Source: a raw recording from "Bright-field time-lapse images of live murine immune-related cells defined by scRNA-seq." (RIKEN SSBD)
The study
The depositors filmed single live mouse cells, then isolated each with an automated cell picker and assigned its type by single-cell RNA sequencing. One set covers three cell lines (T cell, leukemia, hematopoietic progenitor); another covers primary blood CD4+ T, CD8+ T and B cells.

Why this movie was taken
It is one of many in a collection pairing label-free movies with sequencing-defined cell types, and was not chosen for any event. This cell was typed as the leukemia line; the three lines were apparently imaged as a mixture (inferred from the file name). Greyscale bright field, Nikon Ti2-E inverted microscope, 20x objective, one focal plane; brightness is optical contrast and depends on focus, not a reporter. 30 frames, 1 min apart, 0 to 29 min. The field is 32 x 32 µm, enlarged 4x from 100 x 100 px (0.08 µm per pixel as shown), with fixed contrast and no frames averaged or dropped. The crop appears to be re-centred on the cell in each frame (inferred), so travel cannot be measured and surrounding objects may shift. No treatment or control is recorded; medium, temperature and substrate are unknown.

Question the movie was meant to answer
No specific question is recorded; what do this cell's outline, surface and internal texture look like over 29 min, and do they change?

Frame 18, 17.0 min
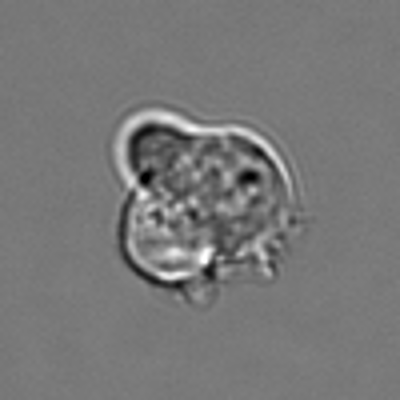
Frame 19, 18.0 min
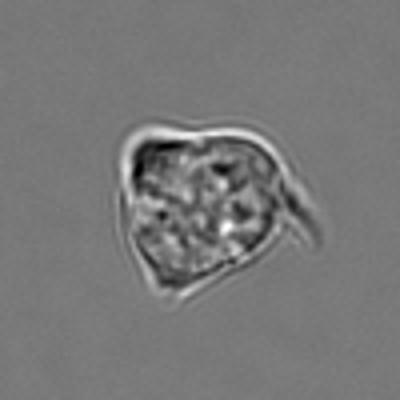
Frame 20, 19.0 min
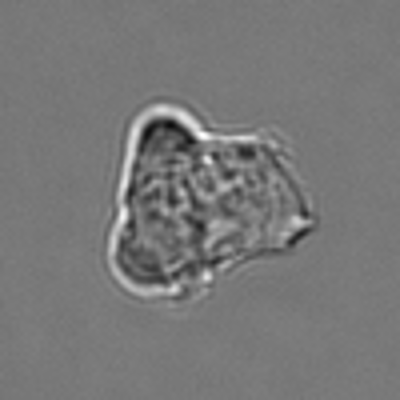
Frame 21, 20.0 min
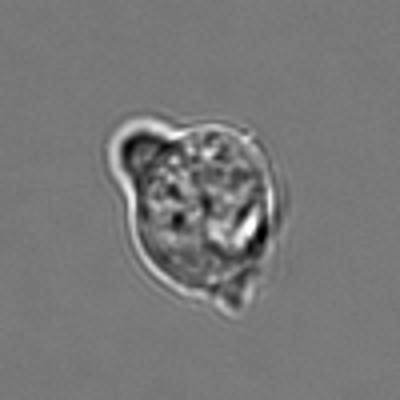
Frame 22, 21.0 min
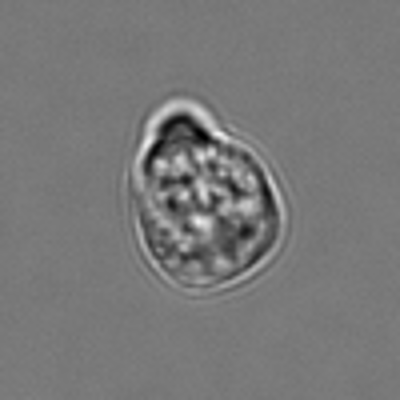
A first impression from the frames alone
Visible ruffling and forward progress come apart. Seen: at 17 min ragged projections cover much of the leading side; at 21 min the outline is smooth with no visible ruffle. From the notes, the cell moved less than 2 µm in the minute ending at 17 min but about 7 µm in the minute ending at 21 min and nearly 10 µm in the next. Established: leukocytes can advance by actin-rich lamellae or by pressure-driven, bleb-like expansion. Inference: the cell may switch between these modes, or ruffles may be lamellae that failed to grip the substrate. One-minute sampling could miss a brief veil.

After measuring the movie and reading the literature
Ruffles in snapshots do not track cell speed
A crawling mouse leukemia cell was once ragged at the front while nearly stopped and once smooth while moving fast, but ruffles at its front are not correlated from one one-minute picture to the next, so this does not show that it changes how it moves.

The tests that would decide the mechanism (second-scale filming, an actin label, adhesion imaging) cannot be run on this record. What follows concerns one cell, with three other leukemia cells for comparison.

The cell crawls. Its travel is hidden by the re-centred crop but can be read from faint background texture, with 0.3 µm per minute of error judged from a static cell group. It covers 156 µm in 29 min, 139 µm net, away from a dark trailing knob.

The reader's contrast is real. At 17 min the leading side is ragged after a minute of 1.8 µm; at 21 min it is smooth after 6.8 µm, followed by 9.8 µm. The smooth front is among the two smoothest at all settings; the ragged one is unexceptional and its rank depends on the sector measured.

But these are two frames chosen from thirty. The smoothest front, at 16 min, goes with slow movement, and the front at 22 min is ragged after 9.8 µm. Across the movie, front ruffling is not significantly correlated with speed before or after the picture, nor in three other leukemia cells. This excludes a strong link better than a moderate one: power was 83% for a correlation of 0.6, 40% for 0.4. One result points the other way: in this cell, ruffling correlates nominally with how far the front edge has just advanced (rho 0.39, p 0.04; weaker, 0.36, after removing thin projections).

A snapshot seems to say little about the minute around it. The index is repeatable on one frame (0.80) but shows no detectable memory from minute to minute in four of four leukemia cells, though the limits are wide. The smooth picture is flanked by ruffled ones. That no fast minute of this cell was smooth at both ends (0 of 8) is what chance gives, and 3 of 24 in the sister cells were.

At 21 min the footprint is the smallest of the movie, the rear having just gained on the front; a ragged extension follows. The smooth outline may be a retraction phase. Ruffling goes with recent elongation here but not in three sister movies, so this is only a suggestion.

Neither a bleb-like mode nor failed adhesion is established or excluded. The nearest opened paper already separates front sheets from locomotion: in HL-60 cells they last about a minute and are dispensable for movement in collagen (PMC5614560). Zebrafish neutrophils slow while front actin is active, then run (PMC9225946). The record reports nothing on motility.

Verdict: the observation is sound and the tracking useful, but sampling once a minute and choosing two frames can produce the contrast.

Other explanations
1) Brief switch to a pressure-driven, bleb-like mode around 21 min (about 10%). For: smooth rounded front, fast; rounded bulges occur in frames 4 and 18; 3 of 24 fast minutes in other leukemia movies are smooth at both ends. Against: frame 22 is a compact rounded cell without a discrete bulge, ruffles at both neighbouring frames, and an equally smooth front (frame 17) goes with slow minutes. Untested: no actin or cortex label.
2) Ruffles are lamellae that failed to grip, so the cell stalls (about 10%). For: ragged front in the slow minutes ending at 17 and 18 min. Against: ruffled fronts also follow fast minutes (frame 23, RI 0.27, after 9.8 µm; frame 11, RI 0.42, after 13.7 µm, the repaired shift), and RI relates if anything positively to prior front advance. Adhesion cannot be seen.
3) Thin veil present at 21 min but out of focus or too faint (about 15%). The gain-raised view saturated and tells nothing, so this stays open.
4) Tracking or stage artefact: excluded at the scale claimed (noise 0.3 µm/min; the triple 20-21-22 min closes).
5) Passive drift: not favoured. The knob trails and ruffles lead; net travel in the other plate-15 movies is 11.7 µm (plate15_22) and 1.1 µm (plate15_33), but possibly in other wells.

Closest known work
PMC5614560 (opened, passages read), the nearest: HL-60 cells; lamellar pseudopods and rosettes live about 60 s, mostly do not touch the coverslip, collapse into filopodia-like tangles, are dispensable for locomotion in collagen and help turning. Same: ragged transient front sheets in a fast leukocyte-type cell, protrusion separable from progress. Differs: human line, lattice light sheet, Arp2/3 inhibitor. Left as new: only a label-free instance in one mouse leukemia cell.
PMC9225946 (opened, passages read): zebrafish neutrophils slow while front actin is stimulated (search), then run with fast actin flow. Same: active front during slowing, then speed. Differs: in vivo, wound gradient, actin reporters.
PMC5800805, PMC4328143, PMC9337749 (not opened; abstract openings): pseudopod versus bleb migration and switches to fast contractile motility; the reader's first inference. 
PMC9763939 (not opened; abstract opening): amoeboid migration of B-leukemic and lymphoma lines under confinement.

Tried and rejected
Opening-residual fringe area: under-reads frame 18, replaced by the edge-energy index. Speed before, after, averaged and maximum of end frames, two indices: lowest p 0.12 in the main movie, 0.11 in any movie. Dropping the repaired frame 10-11 interval: rho 0.20 and -0.05. Sector widths 45 to 120 degrees: frame 22 stable, frame 18 not. Extension-phase link with stronger openings: main movie only. Gain x3 search for a faint veil: saturated. 'No fast minute smooth at both ends' as evidence: dropped, at chance and not true of other cells. Two movies were not opened (limit of five). EXCERPTING: 1-min sampling and selection of 2 of 30 frames can by themselves produce the contrast; re-centring hides travel but did not create it; the enlargement from 0.32 µm pixels and single focal plane could hide a thin veil.

